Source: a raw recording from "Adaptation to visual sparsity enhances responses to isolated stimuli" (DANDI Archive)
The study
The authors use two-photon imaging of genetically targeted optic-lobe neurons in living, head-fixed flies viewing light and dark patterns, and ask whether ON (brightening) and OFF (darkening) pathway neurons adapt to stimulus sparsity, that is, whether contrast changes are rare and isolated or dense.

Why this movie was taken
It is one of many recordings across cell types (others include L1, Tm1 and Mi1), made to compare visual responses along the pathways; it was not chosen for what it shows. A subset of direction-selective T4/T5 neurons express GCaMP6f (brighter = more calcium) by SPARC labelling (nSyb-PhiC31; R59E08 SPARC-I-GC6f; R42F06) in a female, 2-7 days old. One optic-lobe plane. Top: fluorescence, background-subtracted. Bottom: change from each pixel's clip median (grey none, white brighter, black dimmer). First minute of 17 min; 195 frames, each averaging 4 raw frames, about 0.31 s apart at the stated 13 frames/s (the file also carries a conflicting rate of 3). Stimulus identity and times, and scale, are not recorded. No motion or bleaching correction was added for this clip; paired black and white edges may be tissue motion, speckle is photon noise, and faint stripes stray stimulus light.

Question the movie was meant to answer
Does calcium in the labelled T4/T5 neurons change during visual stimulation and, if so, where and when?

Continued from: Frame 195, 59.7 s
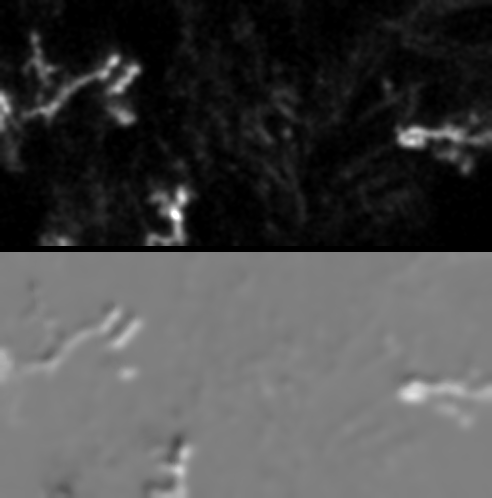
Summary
T4 and T5 neurons compute motion direction in their dendrites, T4 from ON and T5 from OFF inputs (known from other work), and carry it to the lobula plate. Depolarisation by a preferred edge lets calcium in through voltage-gated channels, which brightens GCaMP6f.

Here the labelled neurites began largely out of view (0.0 s) and emerged over about 3 s, probably as tissue depth settled. Fine neurites near the middle then flared briefly, different ones at different times: the bead and upper streak at 0.6 and 3.1 s, a neighbouring streak at 1.5 and 13.2 s, the whole cluster in order from 24.9 to 26.8 s, a parallel branch alone at 34.2 s, a thin neurite beside the cluster at 45.8 s and the cluster again from 46.2 s. Smaller flares appeared in a beaded neurite (12.9, 38 and 42 s) and a hooked one (34.8, 37.8 and 57.5 s). The lowest knob and its side branch brightened at 24.3 s. Otherwise the knobs, looped terminal and lower arbor gained and lost signal together (8.6, 20.6, 32.9, 51.1 and 59.7 s), mostly through movement and depth change.

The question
The movie answers this partly. Calcium very probably changes in some labelled neurites, mainly the middle cluster. The best evidence runs from 24.9 to 28.3 s: neurites already in view brightened about fourfold in place, stayed bright while the tissue jerked back, then faded by half in 0.6 to 0.8 s. Frames with the terminals at a matching depth do not predict these flares, nor those at 0.6, 3.1, 34.2 and 45.8 to 47 s, so depth alone does not explain them. The short neurite's long gain, seen at 19.7 s, is weak evidence, because it was raised mostly when a neurite entering the plane was also visible. Most changes in the bright terminals cannot be separated from movement, as their paired edges at 19.7 and 59.7 s show; the lowest knob at 24.3 s is the best exception. In another fly's T4/T5 recording, flares also lasted about a second, but their times did not reliably match these. Without stimulus times, no response can be tied to vision, direction, ON or OFF, or adaptation.

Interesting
1. Neighbouring neurites peaked in sequence, and the sequence changed. At 25 s the long branch led the beads by about 0.3 s and the parallel branch followed by 26.5 s; at 46.5 s the beads led and the long branch lagged by about 0.6 s. Edges crossing adjacent receptive fields from different sides, or different cells intertwined in one bundle, could do this. Confidence is moderate to high for the order and low for its cause. Tracing the cells in a stack and reversing the edge direction, with known stimulus times, would test it.

2. The dim fine neurites gave clearer responses than most brightly labelled terminals. The terminals may prefer other directions, or high resting fluorescence and movement may hide their calcium; the lowest knob's brief flare shows that a terminal response can emerge. Confidence is low. A calcium-insensitive red marker, motion correction and edges in all four directions would separate these.

3. Some signals outlast GCaMP6f decay, which halves in about 0.4 s in fly larval boutons [PMC4846379]: the middle cluster had a slow tail near 27.7 s, and its long branch stayed raised from 47 to 50 s. Continued or repeated calcium entry is possible, as is slow depth drift. Confidence is low to moderate. Faster volumetric imaging with single, isolated edges and blank periods would test it.

